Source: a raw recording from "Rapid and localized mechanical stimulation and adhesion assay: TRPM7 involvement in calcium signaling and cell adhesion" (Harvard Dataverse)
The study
The authors vibrate the gel beside cultured human umbilical vein endothelial cells (HUVECs) with a glass probe and record intracellular calcium. One series varies the gel coating to alter adhesion; another compares siRNA against the channel TRPM7 with non-targeting siRNA.

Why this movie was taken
It is one of many recordings in the coating series, not selected for its content. The polyacrylamide gel (about 20 kPa, 37 °C) had no crosslinker and no fibronectin; no siRNA. Left: DIC. Right: same field, YPet/ECFP ratio of the Cameleon calcium sensor (higher = more calcium), log colour scale: blue 1.5 or less, cyan 2.0, green 2.7, yellow 3.7, red 5 or more. Brightness follows sensor fluorescence; colour in dim areas is unreliable. 40x widefield; pixel size not recorded (about 0.4 µm, inferred). Twenty unevenly spaced frames at 0, 30, 60, 90, 120, 200, 204, 214, 223, 233, 244, 253, 263, 272, 302, 332, 362, 392, 406 and 436 s. The stimulus falls between frames 5 and 6, while imaging was paused: a probe set about 6 µm from the cell edge vibrated briefly (about 207 Hz) and was lifted. The vibration is not filmed and the probe position is not logged. Fluorescence was smoothed and background-subtracted; no bleach or drift correction.

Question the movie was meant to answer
Does the calcium ratio in a cell on uncoated gel change after the vibration and, if so, when, where and by how much?

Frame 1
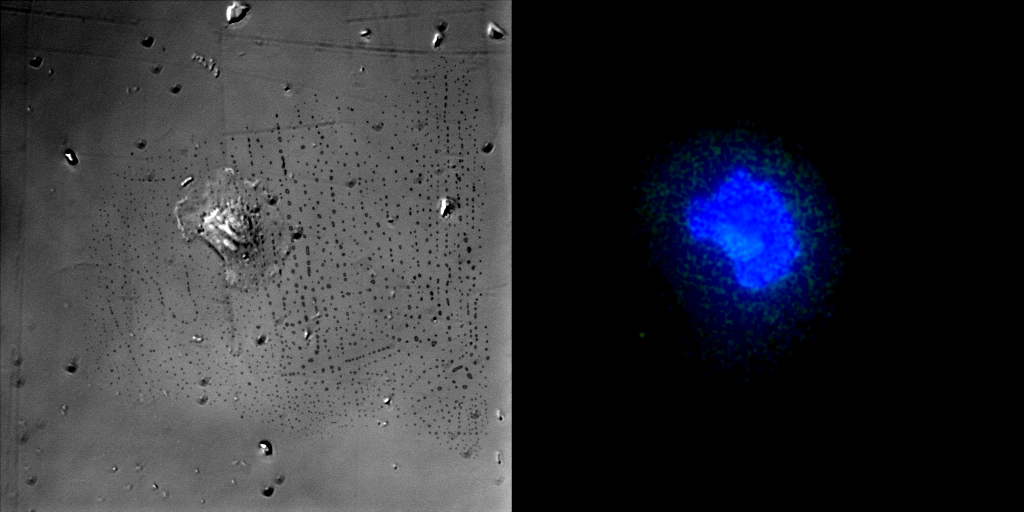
This endothelial cell is at rest, with low calcium before any stimulus. A resting HUVEC keeps cytosolic calcium near 100 nM because pumps send it out across the plasma membrane and into the endoplasmic reticulum. Calcium rises when plasma-membrane channels open or IP3 receptors release the ER store. Cameleon reports this: calcium-bound calmodulin folds onto its partner peptide, bringing ECFP and YPet together and raising the ratio.

The experiment asks whether gel vibration reaches that machinery. In other work, force passes through integrins and actin to stretch-sensitive channels, and TRPM7 is the candidate in this study. Here the gel carries no crosslinker or fibronectin, so integrin coupling should be weak, though serum or cell-secreted matrix could still provide some footing.

The cell is alone, with no neighbour to pass it signals. It has nevertheless attached and partly spread, with a thick, granular body near one concave edge and thin, ruffled lamella around it. The ratio is near the bottom of the scale, about 1.5, throughout the cell. It is slightly higher over the thick body, probably around the nucleus; this could be a real calcium difference or an effect of thickness and background. The speckled halo outside the cell is too dim to read as calcium.

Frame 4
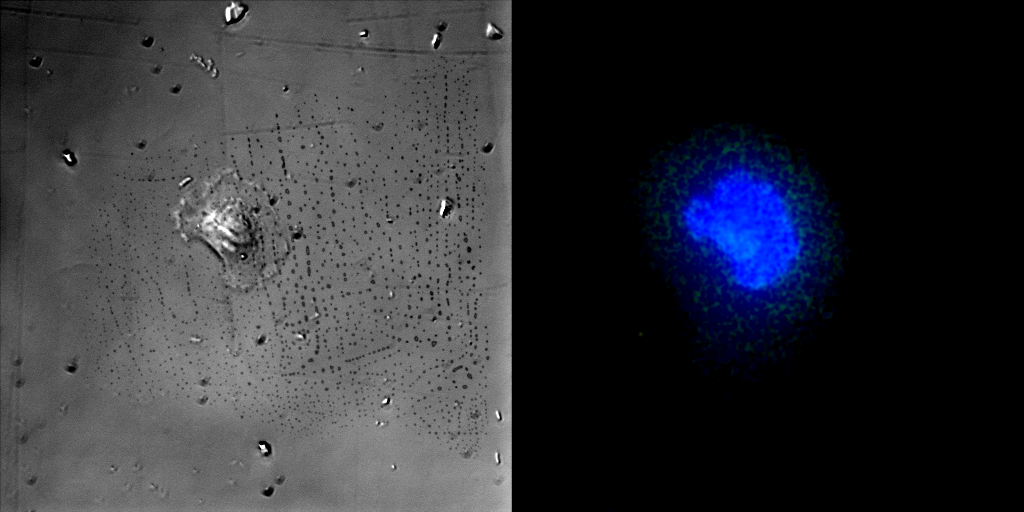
The cell keeps its calcium at rest throughout this pre-stimulus period, with pump extrusion and leak apparently in balance. By the listed acquisition times this fourth frame is at 90 s, not 69 s. The ratio averages about 1.57 to 1.58 in every frame, and no wave or local burst appears. Brief events could still have fallen between frames 30 s apart. The patch over the thick body stays only slightly higher, at about 1.60 to 1.63; it becomes a little more diffuse by 90 s but is as strong as at 0 s. A patch that persists in place without spreading fits a thickness or background effect better than an active release site.

The cell is mechanically active even so: ruffles along the lamella change shape and the granular body rearranges slightly, while the overall footprint and concave edge hold. Actin turnover probably drives this, without any detectable calcium rise. This quiet baseline means that a later jump would be easier to attribute to the vibration.

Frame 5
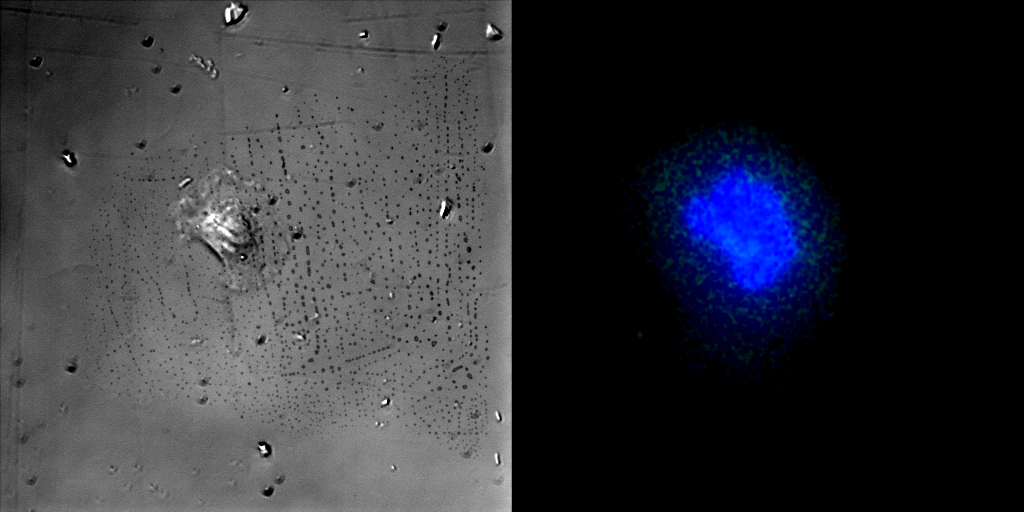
The cell still holds its calcium at rest, and by the listed times this fifth frame falls at 120 s, the last before the vibration. The Cameleon ratio averages about 1.56 across body and lamella, with no local burst or spreading wave, so pumps still appear to balance leak and ER release.

The slightly higher patch over the thick body has faded from about 1.63 to 1.59 and is now barely distinct from its surroundings. Thickness alone would not make it fade. A small focus shift is the likeliest cause, because objects at different heights on the gel sharpen or blur in opposite ways over the same frames; slow YPet bleaching or a slight real fall in calcium cannot be excluded.

The cell keeps its footprint and concave edge: measured against the gel, the margin stays within about a micrometre of where it was at 0 s. Its lamella shows weaker DIC relief on the side away from that edge, which the same focus shift would explain, and there is no retraction or detachment before the stimulus.

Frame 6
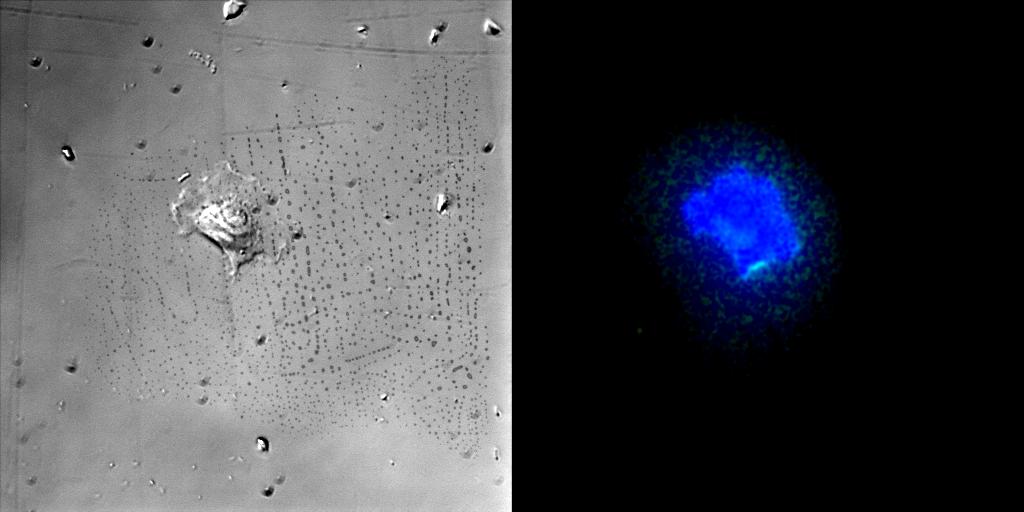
The cell has pulled in part of its margin, and a narrow strip there now shows a higher calcium ratio. By the listed times this sixth frame is at 200 s, the first after the vibration. Measured against the gel, the lamella beside the end of the concave edge has withdrawn by roughly 5 µm, while the very end of that edge, still held near its old position, is left as a sharper tip. Along this retracted margin the Cameleon ratio peaks near 2.0 in a strip about 10 µm long and a few micrometres wide, while the rest of the cell averages about 1.57, so no cell-wide rise is present.

Local entry through stretch-activated channels could raise calcium here, with actomyosin contraction or lost adhesion pulling the edge in. In earlier work with this kind of gel vibration, HUVECs answered with entry through such channels, and the response stayed mainly local when ER release was blocked [PMC3203865]. But a thin rim exactly where the edge moved could also be a ratio error, if the margin shifted between the two exposures. A misalignment of the whole image is less likely, because the cell's other steep edges show no such strip. A brief global transient could also have ended unseen during the pause.

DIC relief is sharp again and the body patch is slightly clearer, so their earlier fading was probably mostly defocus rather than flattening or bleaching.

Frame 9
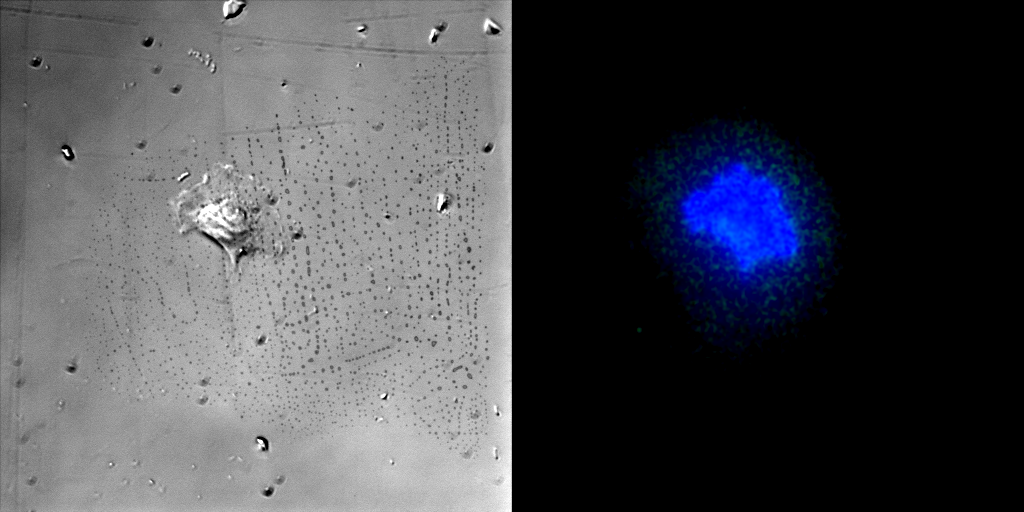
The cell clears the narrow high-ratio strip within seconds while its margin goes on pulling in. By the listed times, the strip seen at 200 s is down to a faint trace at 204 s, about 1.65, and gone at 214 and 223 s. The rest of the cell stays near 1.57, with only the familiar slightly higher patch over the thick body, so no calcium wave spread inward from the edge.

The margin bows inward beside the tip, by about 1.5 µm in the first 4 s and then ever more slowly, adding perhaps 3 to 4 µm by 223 s. The thick cytoplasm draws back a little from the tip too, but a thin, flat pad stays at its end without moving on the gel, like a retraction fibre with a foot still attached. Actomyosin tension on weak adhesions probably drives this.

A brief local influx could be buffered and pumped out this quickly. An edge retracting fast between the two exposures would also give a rim that fades as it slows. At the speed seen after 200 s, however, edge motion would probably make only part of a rise from about 1.57 to 2, so it would have to have been moving faster just then; neither reading can be excluded. Either way, continued retraction needs no sustained calcium rise detectable here.

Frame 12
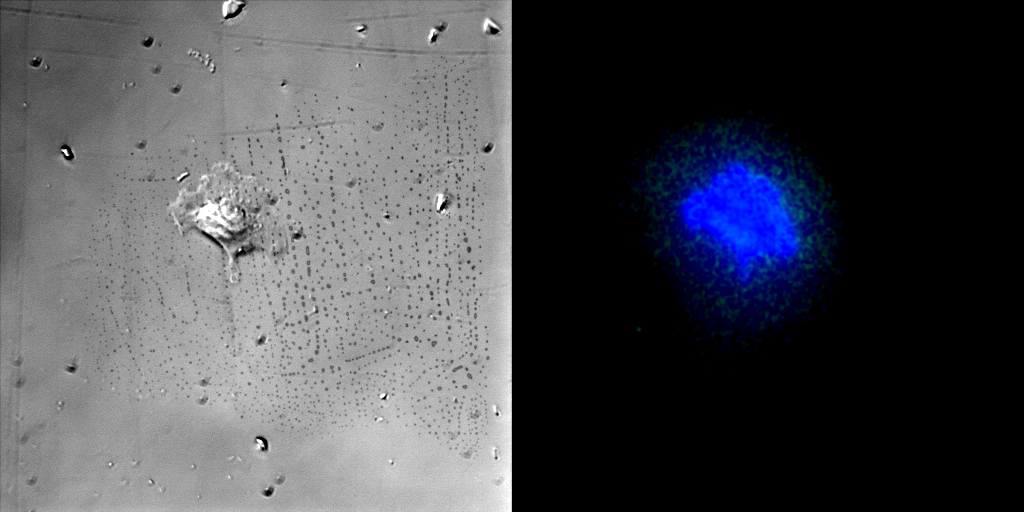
The cell keeps the far end of its drawn-out tip fixed on the gel and refills it with cytoplasm, so that a slender process is left standing as the margin beside it recedes, with calcium still at rest. By the listed times this interval runs from 223 to 253 s. The outer end of the process does not advance measurably. What changes is the thin pad there, which becomes a clear, rounded foot in DIC, while Cameleon signal in it rises by roughly a tenth, so cytoplasm is flowing in.

A purely passive tether would be expected to thin rather than thicken and fill. Cortical tension squeezing cytoplasm into an attached fibre, or local actin polymerisation widening a small lamellipodium at its foot, could each do this; no actin marker separates them. The retraction-fibre idea therefore still holds for the attachment, but the fibre is a living, filling one.

The process and the rest of the cell stay near 1.57, and the slightly higher patch over the thick body only flickers. Neither a delayed wave nor a return of the rim signal appears. The vibration has left no sustained calcium rise here, and the process fills without a detectable one.

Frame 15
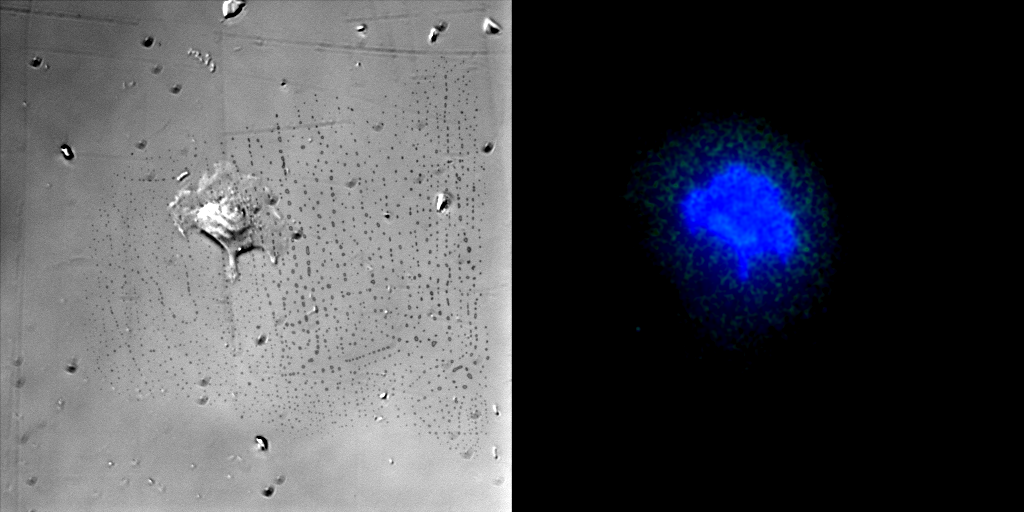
The cell holds its process at a constant length and, with calcium still at rest, reshapes the neighbouring lamella. By the listed times this interval runs from 253 to 302 s. The end of the process stays where it was on the gel, so its foot probably still adheres there, while the foot itself thickens and ruffles and gains more Cameleon signal until 272 s.

Between 272 and 302 s the cell draws a second, shorter point from the next lamellar corner, and the margin between the two becomes a smooth inward arc. In other adherent cells such arcs form between adhesion sites, where line tension in an edge bundle balances tension in the cortex [PMC8391736], so this edge is probably held taut between two spots that still grip. The second point also reaches about a micrometre outward, so some local protrusion may contribute.

The Cameleon ratio stays near 1.55 to 1.58 in body, lamella and both points; the thick-body patch is slightly clearer at 272 s, within its usual flicker. No high-ratio rim accompanies this reshaping. The edge moved only about a micrometre in 49 s, however, against roughly 5 µm across the pause and 1.5 µm in the 4 s after it, so the absence of a rim here does not tell us whether the one at 200 s came from calcium or from fast motion.

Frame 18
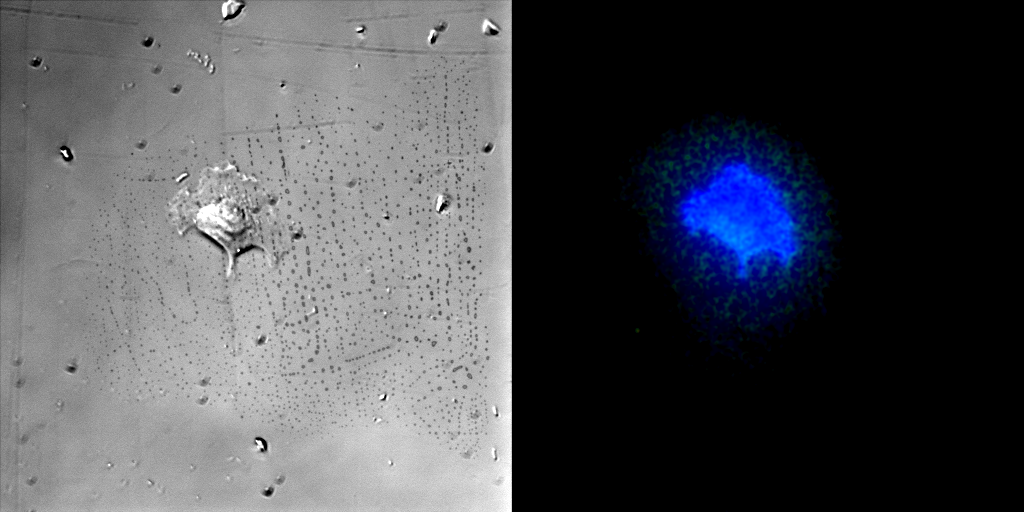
The cell lets its process go and draws it in, while tension goes on shaping the margin beside it. By the listed times this interval runs from 302 to 392 s. The process loses its flared end and tapers to a thinner point, yet its tip holds its place on the gel until 362 s. It then shortens by about 1 to 2 µm by 392 s, as if its foot had lost grip and actomyosin pull were now slightly ahead. The second point stays out and the arc between the two becomes cleaner, supporting the idea of free edge held taut between two adhesive spots. On the far side the lamella keeps ruffling, with a crisper scalloped rim by 392 s, and that margin creeps outward by a micrometre or so, so actin there remains active.

The Cameleon ratio steps up slightly at 332 s and stays up through 392 s. The cell average goes from about 1.57 to 1.60, and the thick body from about 1.58 to 1.63 to 1.66. The step is about 2%, only slightly above the pre-stimulus range. A small calcium drift is possible; focus, background or unequal bleaching of the two fluorophores is as likely. No wave or rim signal appears.

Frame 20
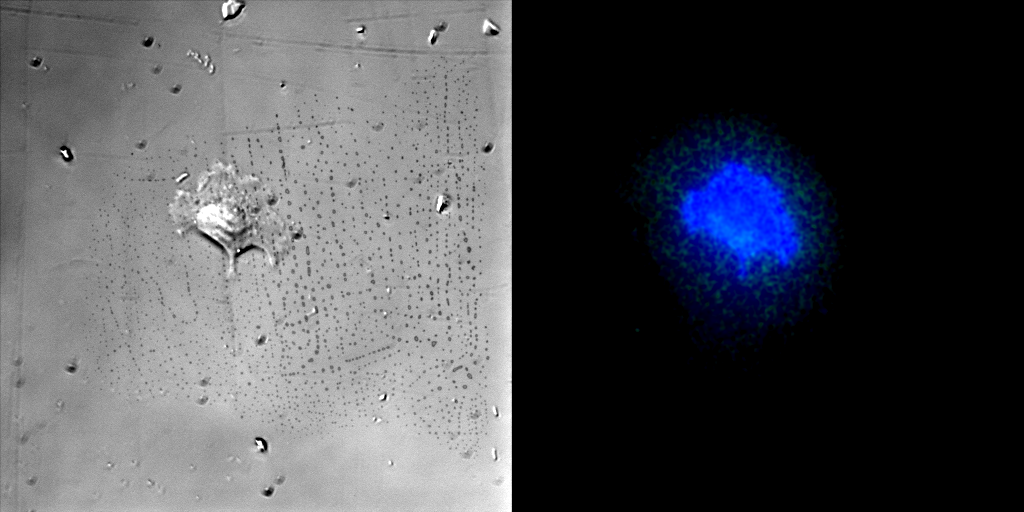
The cell ends the recording with calcium close to rest and its concave margin still under tension. By the listed times this interval runs from 392 to 436 s. The first process keeps roughly its length, perhaps a little shorter by the end, and the second point still holds the other end of the arc. Adhesion and actomyosin pull are probably near balance there. The process narrows and looks fainter in the Cameleon image at 436 s, which could be slight defocus or a little cytoplasm draining back into the body.

The slightly higher ratio over the thick body weakens at 406 s and partly returns at 436 s. The cell average nevertheless stays at about 1.59, above every frame from 204 to 302 s, so the small upward shift persists. At about 2% it is too small to tell calcium from focus, background or bleaching.

In this cell, then, the only distinct post-vibration change in ratio is the brief, ambiguous rim near 2 at 200 s, gone by 214 s. No cell-wide transient was recorded, but one that rose and cleared between 120 and 200 s would have been missed. One cell cannot show whether weak coupling to uncoated gel is the reason.

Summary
A resting endothelial cell keeps cytosolic calcium low by pumping it out across the plasma membrane and into the ER. Opening membrane channels or IP3 receptors raises it, and the Cameleon ratio follows. By the acquisition times, this lone HUVEC held a ratio of about 1.57 from 0 to 120 s while its lamella ruffled and its margin stayed in place on the gel.

At 200 s, after the unfilmed vibration, the lamella beside the concave edge had withdrawn by roughly 5 µm. A thin rim there peaked near 2, was faint at 204 s and was gone by 214 s. The margin kept retracting, ever more slowly, to about 223 s. The end of a narrow tip stayed fixed on the gel, so the receding margin left it standing as a slender process, which filled with cytoplasm up to 272 s. By 302 s a second point stood beside it, with a taut arc between. The process shortened by 1 to 2 µm between 362 and 392 s, and the arc persisted to 436 s. Actomyosin tension, local adhesion and actin protrusion probably shaped these changes, which proceeded without a clear sustained calcium rise.

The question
The movie answers this partly. The cell shows no cell-wide calcium transient: its mean ratio stays between 1.55 and 1.58 from 200 to 302 s, against 1.56 to 1.58 before. From 332 s it sits at 1.59 to 1.60, a shift of about 2% that focus, background or bleaching could produce. The colour scale also stops at 1.5, so small falls are hidden.

The only candidate response is the rim at the retracting margin, about 2 at 200 s, faint at 204 s and absent at 214 s. It could be local calcium entry or, at least in part, a ratio error at a moving edge. The same recording method does show responses elsewhere. A cell on full fibronectin rose from about 2.0 to 4.0 and was still raised about 10 s after imaging resumed. One other uncoated cell rose from 1.8 to about 2.35 near one edge and faded over about a minute, while two further uncoated cells showed no comparable rise. A transient like the fibronectin one would probably have been caught, because imaging resumed directly after the vibration, but a faster one inside the 120–200 s gap would be missed, so its timing cannot be given. Without the probe position or a sham control, neither the rim nor the retraction can be tied to the vibration.

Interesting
First, the margin retracted between 120 and 223 s while the opposite lamella stayed spread. The vibration or probe lift might have broken weak adhesions locally. Spontaneous retraction is a real alternative: unstimulated HUVECs cycle through retractions of about 6 µm/min lasting about 5 min [PMC11378911], fast enough for 5 µm in the 80 s pause. The timing is suggestive only, since the margin was steady before; confidence is low. Sham probe approaches, with filmed probe position and traction measurement, would test it.

Second, the process arose by its foot staying attached while the edge beside it receded, and then it filled and thickened. That the foot did not move on the gel until about 362 s is clear; what held it is a guess, perhaps matrix the cell or serum had laid down on an otherwise uncoated gel. Fibronectin staining, an adhesion marker and an F-actin reporter would separate residual matrix from local protrusion.

Third, the later arc formed between two points without the rim seen at 200 s. Tension may reshape this edge without calcium rising, or the early rim may reflect faster motion, because the edge moved far more slowly by then. Confidence is moderate that no large rise accompanied the arc. Simultaneous two-channel imaging with a membrane-targeted sensor, a calcium-insensitive control and myosin inhibition would test both.

